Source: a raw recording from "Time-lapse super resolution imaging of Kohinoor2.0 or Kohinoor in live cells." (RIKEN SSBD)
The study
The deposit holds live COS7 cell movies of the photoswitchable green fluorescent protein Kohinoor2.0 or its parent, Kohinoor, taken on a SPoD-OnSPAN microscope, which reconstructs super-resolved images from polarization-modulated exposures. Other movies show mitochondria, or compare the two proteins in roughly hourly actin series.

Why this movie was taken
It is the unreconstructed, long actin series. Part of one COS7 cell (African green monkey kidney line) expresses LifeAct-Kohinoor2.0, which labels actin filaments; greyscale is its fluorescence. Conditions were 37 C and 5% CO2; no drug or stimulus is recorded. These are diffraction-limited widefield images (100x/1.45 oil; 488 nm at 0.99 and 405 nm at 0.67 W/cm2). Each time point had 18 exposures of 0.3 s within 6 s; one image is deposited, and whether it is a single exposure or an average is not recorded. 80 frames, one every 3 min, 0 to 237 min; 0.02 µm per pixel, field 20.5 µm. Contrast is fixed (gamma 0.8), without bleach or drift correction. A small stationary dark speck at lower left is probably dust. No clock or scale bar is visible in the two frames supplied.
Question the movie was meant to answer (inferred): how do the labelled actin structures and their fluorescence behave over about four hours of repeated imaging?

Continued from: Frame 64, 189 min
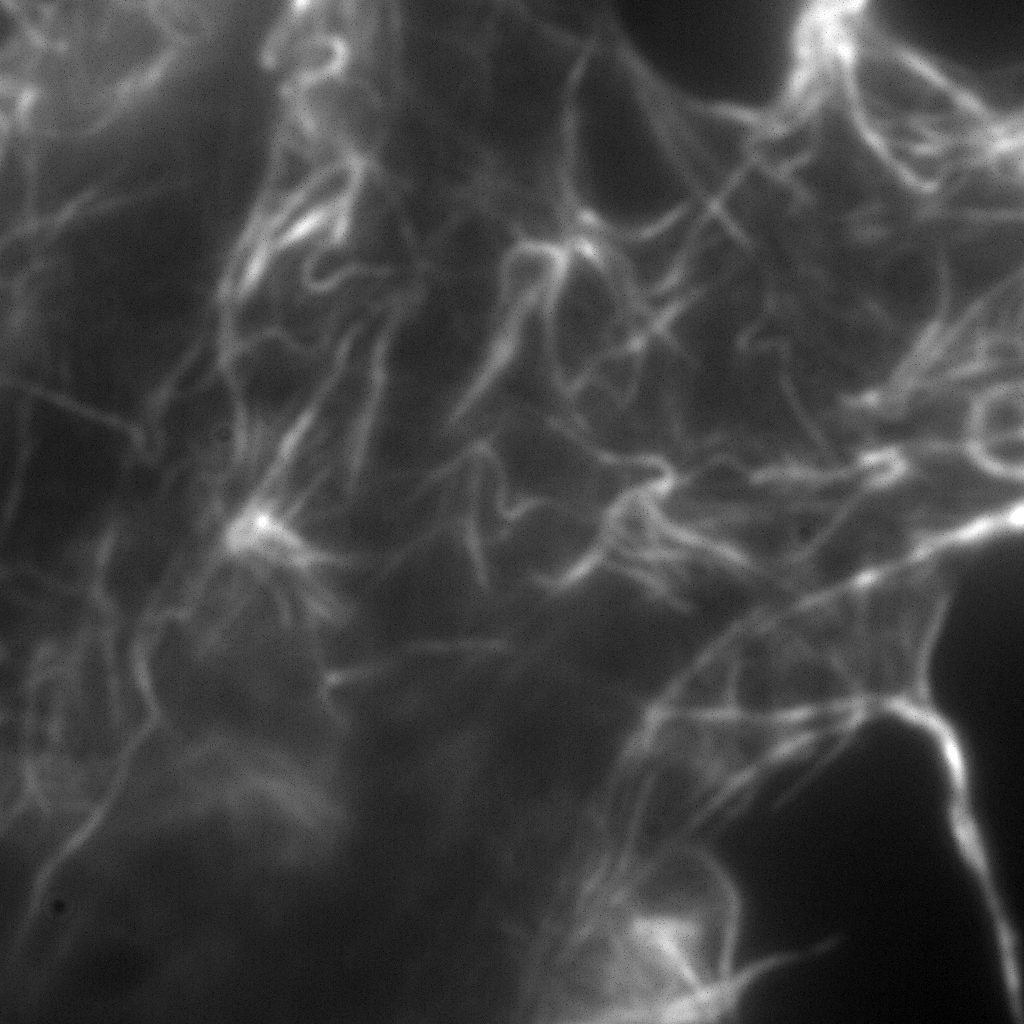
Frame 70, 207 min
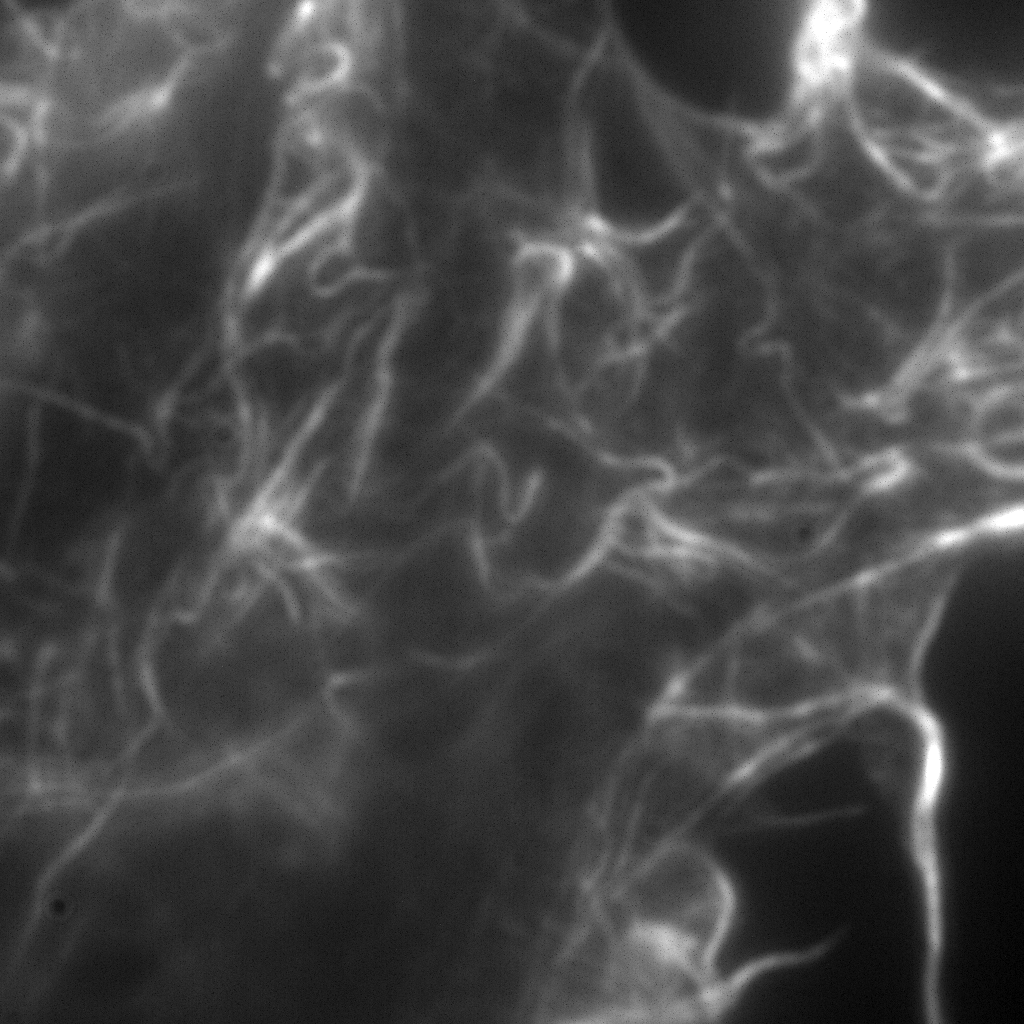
The cell keeps swinging the web's stem while opening a new thin sheet behind it. The stem's outer part sweeps about 1.5 µm farther toward the lower node, and its two bright swellings give way to one thick segment near the bend by 201 min. Actin may be compacting there, or folding as the stem is pulled, although focus could contribute. From 195 min faint membrane fills the angle beneath the bend, then spreads along the stem by 207, which supports the scaffold idea. The short barb below the shaft is absorbed into it, and a thin spike appears in the concavity at 201, advancing about 0.9 µm by 204 and 0.5 µm more by 207.

Inside, the oblique strand to the upper node parts by about 201 min, leaving a curl there, consistent with lost tension. The kinked limb does not regain its old link: it curls up on itself into a free hook, as a bundle without tension would. The other half of the broken bundle, still rooted in the neighbouring node, reaches back toward the star's straight leg, so a new connection may be replacing the lost one. The bright star at the foot of the long bundle dims and splays at its core, while a long curved strand sharpens below it, perhaps newly bundled or newly in focus. The visible wall of the ring thins and dims.

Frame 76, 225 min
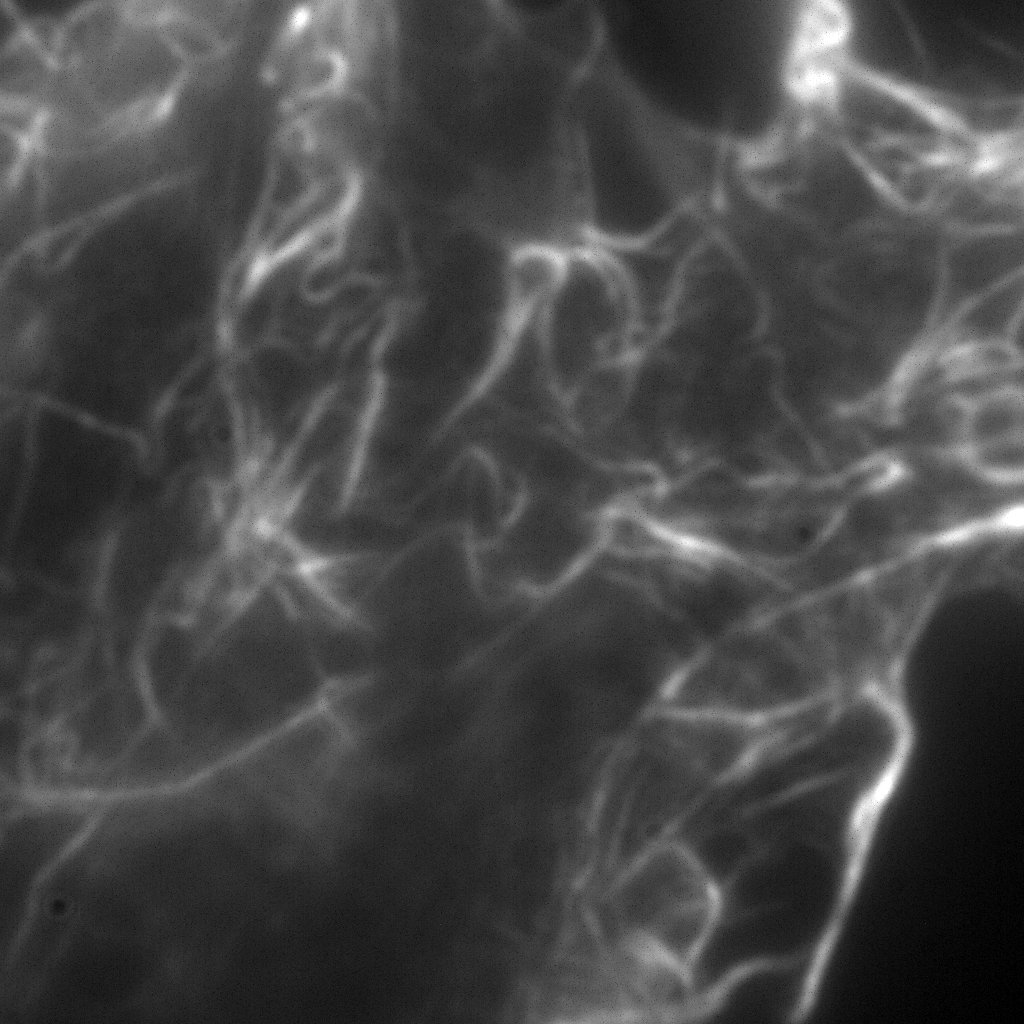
The cell folds its stem back toward the lower node, turning the concavity between them into a webbed, nearly enclosed pocket. The outer stem sweeps about 2.5 µm, and by 225 min the lower node's spike meets or overlaps it, repeating the earlier spike contacts on a larger scale. The thin spike reaches the stem by 216 as sheet spreads around it, then remains as an internal rib, again suggesting a scaffold. Sheet also thickens along the upper margin from about 216 and advances.

The stem's thick segment dims near the bend while another brightens about 1.7 µm farther out by 213 to 216, near the spreading sheet's edge. It then drifts back toward the base, as retrograde actin flow or inward pulling could produce. The swelling is therefore probably mobile actin or a fold rather than a fixed reinforcement.

Inside, strands beside the central crossing gather into one bright bundle, and the long-kinked strand appears straighter, perhaps regaining tension, though it also dims. The free hook near the star fades. The ring looks rounder at 225, but a small whole-image step then brings more of it into view, so no change in the ring itself can be inferred.

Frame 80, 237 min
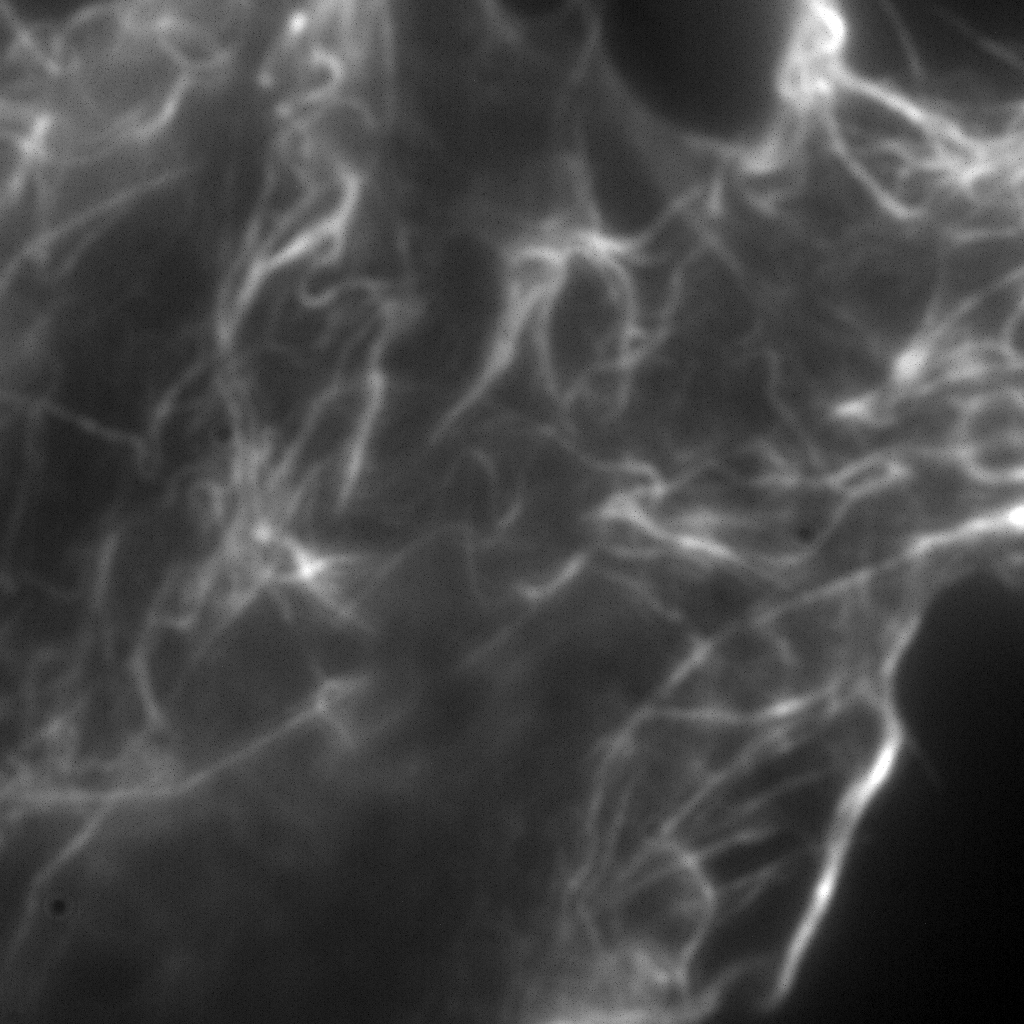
The cell slows its inward fold and fills the pocket from within. The outer stem sweeps only about 0.5 µm farther, against 2.5 µm in the previous 18 min, as if the webbing or its contact with the lower node's spike resists it. From about 228 min, parallel ribs lengthen from that node's loop toward the stem, and faint sheet fills the gaps between them. The stem's thick segment moves back another 0.7 µm as a second focus forms farther out, supporting mobile actin or folds. The web still probes outward: a faint spike about 1 µm long stands at the bend by 234 min and is slightly longer at 237.

Inside, the curved strand that had reached back toward the star parts again from its node at 237 min, the star's brightest point shifts to a neighbouring node, and foci brighten near the ring. Much of this appears abruptly at 237 min, so focus may contribute.

Across four hours, new actin structures stay clearly labelled. Interior fluorescence fell by about 30% in the first 18 min, then recovered, and ends within about 10% of its starting level, so there is no progressive net fading. Bleaching itself may still be hidden by new probe, actin build-up, focus or switching, and light effects remain unmeasured without controls.

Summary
This COS7 cell carries load through interlinked actin bundles and rebuilds them locally, so the whole network persists while individual links come and go. At 0 min a cable lined the concave free edge. A thin sheet passed it by 21 min and spikes by 27, and at 39 min the lower node briefly threw out a rounded sheet about 2.5 µm wide; by 72 min the spikes had converged into a pointed wedge. From 78 to 159 min further spikes grew, pivoted and joined it, and sheet followed the new ribs. The upper margin brightened as the old cable frayed, probably because load moved outward. From about 165 min the wedge's bright stem bent toward the lower node, and by 237 min ribs and sheet were filling the pocket it enclosed. Inside, nodes splayed, bundles parted or reconnected, and the bright arc folded into a hook between 159 and 189 min. Branched and bundled actin assembly, crosslinking and myosin pulling are known to cause such changes, but none was measured here.

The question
The movie answers partly. The structural answer is clear for this cell: the node at the foot of the long bundle, recognizable from about 27 min, and a small hook beside that bundle last to 237 min while the edge is rebuilt. Actin dynamics faster than 3 min are missed. Fluorescence does not decline steadily. Across the field it falls about 15% in the first 3 min and about 24% by 18, then rises above its starting level, partly because cell material spreads into view; the interior alone loses about 30% by 18 min and ends within about 10% of its start. So 80 time points cause no progressive net fading, and the stem, absent at 0 min, is bright at 207 and 237. The early fall mixes bleaching, switching state, focus and turnover, and the recovery could include new probe or actin build-up. The true bleaching rate, light-induced effects on protrusion and any advantage over Kohinoor cannot be judged without focus control and sparsely illuminated or parental-probe cells.

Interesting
First, spikes pivot, join and become ribs that sheet follows (42 to 159 min, again 216 to 237). Even a short barb that first pointed away folds back onto the shaft by 114 min. Joining is clear in projection; zippering, known for colliding bundles in fibroblasts (PMC7296148), and scaffolding are moderately likely. Membrane labelling with 3D imaging, and fascin or Arp2/3 inhibition, would test them.

Second, the small concave upper margin retreats about 1.7 µm from 72 to 237 min as the gap beyond it widens, after small whole-image steps are subtracted. The kinked strand behind it moves about half as far, and the node at the foot of the long bundle hardly moves, so uniform stage drift cannot explain it. Local contraction or adhesion loss is plausible, with moderate confidence. Fixed beads with adhesion and myosin II markers, or traction force microscopy, could separate these.

Third, curled actin can last: the small hook beside the long bundle persists throughout, and the ring near the upper margin, in view at the edge of the field well before 159 min, remains at 237. Slack bundles or actin-coated vesicles could produce such forms; confidence is low. Membrane or dextran labelling would reveal vesicles, and laser cutting would test tension.

